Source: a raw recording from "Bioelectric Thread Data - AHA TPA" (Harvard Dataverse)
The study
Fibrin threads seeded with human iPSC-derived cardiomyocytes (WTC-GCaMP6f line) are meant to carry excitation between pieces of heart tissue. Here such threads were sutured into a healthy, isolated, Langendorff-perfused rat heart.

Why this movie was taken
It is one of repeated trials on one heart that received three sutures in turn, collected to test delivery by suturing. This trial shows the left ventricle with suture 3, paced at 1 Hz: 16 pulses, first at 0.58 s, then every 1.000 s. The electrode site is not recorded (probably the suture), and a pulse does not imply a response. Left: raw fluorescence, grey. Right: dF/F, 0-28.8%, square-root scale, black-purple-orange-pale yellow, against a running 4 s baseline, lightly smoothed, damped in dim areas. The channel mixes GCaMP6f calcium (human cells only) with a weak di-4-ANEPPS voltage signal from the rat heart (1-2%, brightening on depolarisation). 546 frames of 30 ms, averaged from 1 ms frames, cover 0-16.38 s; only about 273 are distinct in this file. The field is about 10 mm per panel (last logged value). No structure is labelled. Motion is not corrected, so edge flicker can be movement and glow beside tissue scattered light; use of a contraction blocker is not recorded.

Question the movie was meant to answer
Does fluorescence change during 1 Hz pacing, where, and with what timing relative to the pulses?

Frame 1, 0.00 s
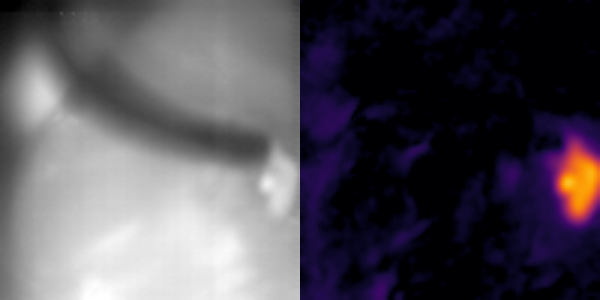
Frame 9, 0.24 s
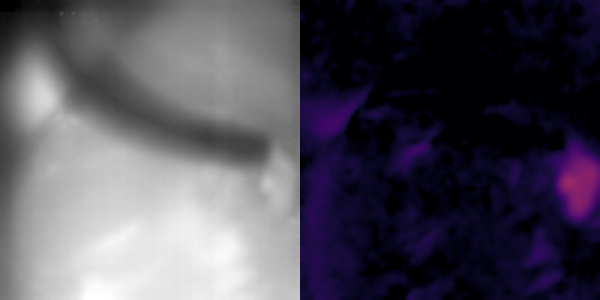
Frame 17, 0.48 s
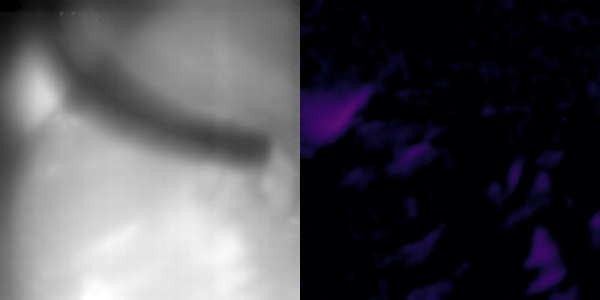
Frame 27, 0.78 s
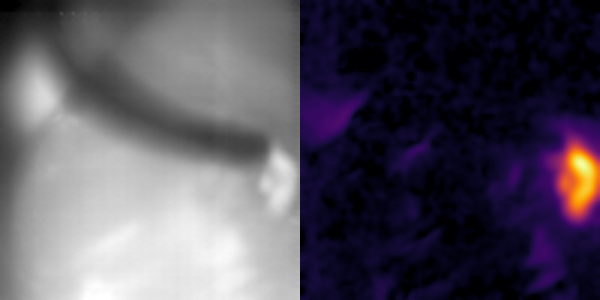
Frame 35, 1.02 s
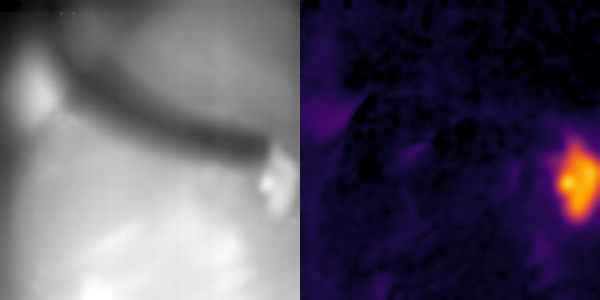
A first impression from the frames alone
A detached faint oval brightens with the graft transient: possible buried thread segment or a host response. A weak oblique oval stands apart from the patch in frames near the graft peak or during its fall (0.78, 0.93, 1.86, 8.87, 14.94 and 15.87 s; fainter at 3.79, 6.07, 9.08 and 12.08 s). It is absent or nearly so at 4.66, 6.52, 8.39, 13.52, 14.46 and 15.39 s, when the patch is dim or just starting. Simple scattered light should fall off smoothly from the patch, whereas this is a local maximum beyond a gap. Human cells in thread buried under the epicardium would look like this, and would mean the graft is active along its track and not only where exposed. Caveat: a streak at the same place is also present at 0.45-0.48 s in graft diastole, so tissue motion contributes, and a surface feature could also redirect patch light. The notes treated only the glow hugging the patch.

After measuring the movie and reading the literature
Detached glow near graft is probably stray light
A faint spot on a rat heart about 1.4 mm from the edge of a flashing patch of human heart cells really does brighten with each flash, but in all four paced trials of this view its timing and strength follow the patch's stray light on nearby muscle, so it is more likely a surface catching that light than a hidden piece of living thread.

A patch of human cardiomyocytes flashes with every 1 Hz pulse at the right edge of this rat heart. The first reader saw a second, faint oval further in and wondered whether it was buried thread. No histology or surface map exists here, so the cause cannot be settled; the timing can be tested.

The oval is real. In the raw grey panel the pulse-locked change is 0.67% there, 0.46% in the gap and 17% in the patch. It lies 1.4 mm from the patch edge and is present in 4 of 4 paced trials of this view, all on one heart. The heart itself beats near 3 Hz whatever the pacing, so single frames mix host flicker with graft signal; locking to the pulse frequency separates them. Pulse-locked motion is about ten times too small.

Light from the patch explains it best. In 4 of 4 trials the oval lags the patch mean by 20-30 ms, as do five patches of muscle in other directions (20-40 ms). The ratio of oval to one such halo site stays at 1.09-1.11 in all four trials, even at 2 Hz where the patch skips beats. Excitation crosses the patch slowly, about 100 ms over roughly 1 mm, so thread lit up by conduction from the near edge should be later than that edge. A planted test signal copying the near edge was recovered at 50-70 ms, and later when delayed; the oval and its local excess both come earlier in 4 of 4.

Some results pull the other way. Smooth scatter does not make a peak: the oval is about 1.5 times brighter than most other muscle at its distance. Its local excess is 20 ms later than the ring around it in 4 of 4 trials; a facet lit mainly by the late near side of the patch would do this, but so might separate cells. Rise times are slow in one trial (178 ms) and less so in the next (156 ms), and vary among halo sites, so they decide little. A test with a twice-firing spot as a second lamp was not significant.

The place falls on rough tissue seen in the unpaced trial 018. That its relief catches the light is inferred.

Processing does not create the peak by dF/F scaling, since it is in the grey panel; 30 ms averaging limits timing, but all sites share it. An edge stripe shows that some ghosting exists, and a camera ghost was not tested.

A live segment, captured directly, is not excluded; I give it 7%. Scatter that blends activity is known (PMC4164003), the record does not mention the oval, and no source paper was found.

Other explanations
Buried live thread segment (about 7%). For: a true peak beyond a gap in 4 of 4 trials, at the probable suture site; its local excess is later than the surrounding halo; other human islands can be separate, such as a spot at (262,118) in 027 that fired only twice. Against: constant gain ratio to plain halo, and activity earlier than the patch's near edge, whereas the patch takes about 100 ms over roughly 1 mm (t50 107 to 209 ms). Not excluded: all cells captured directly by the pulse, or a faster route, with overlying muscle blurring the upstroke. Host response (about 2%): the host runs near 3 Hz under 1, 1.5 and 2 Hz pacing and the oval has a slow GCaMP-like shape. Motion (about 1%): ten times too small for the pulse-locked part, though it makes the slivers. Camera or file artefact (about 2%): a pulse-locked stripe at the extreme left edge, x<10, proves some ghosting of the patch signal in this file; the oval is a compact spot and is not explained by an edge stripe, but a camera ghost was not specifically tested.

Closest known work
Nearest: PMC4164003 (opened, passages), simulated photon scatter in ventricle. Same: scatter blends activity from elsewhere and slows upstrokes. Differs: voltage dye in host muscle, simulation, no bright graft and no detached spot. Left as new: only this instance. PMC7523067 (opened, passages): GCaMP3 grafts with a voltage dye; checks spectral bleed-through and reports variable graft activation; no lateral light-spread test in the passages read. PMC12477673 (opened, passages): small hiPSC tissues under rabbit epicardium detected by calcium dye, with a second waveband subtracted for background and motion; shows that buried human tissue can be detected. PMC4498815 (opened, passages): GCaMP3 human grafts in rat hearts. PMC6004416 (opened, passages): cardiomyocyte-seeded fibrin microthreads conduct at 3.7-24 cm/s in vitro, not delivered to a heart. PMC5003011 (opened, passages): fibrin sutures with hMSCs in rat heart, histology for cells. PMC10952556 and PMC6224482 (motion artefact) seen in search only.

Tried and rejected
Twice-firing spot in 027 as a second lamp: the oval looked like a local peak in its light map, but a shifted-event null gave 0.0135 against SD 0.013, and oval minus gap 0.0051 against 0.0069; nothing is claimed. Rise time as main evidence: withdrawn to minor, because halo sites scatter from 139 to 189 ms. Half-rise of the local excess: later than the halo at 197±3 and 189±5 ms but earlier than the patch near edge at 209 and 211; kept as mixed evidence. Host entrainment as the source of the 1 Hz line: rejected. An earlier draft compared oval brightness only with the brightest other sectors; corrected here. 1 ms timing is not available: the file has 30 ms frames, of which only about half are stated to be distinct.

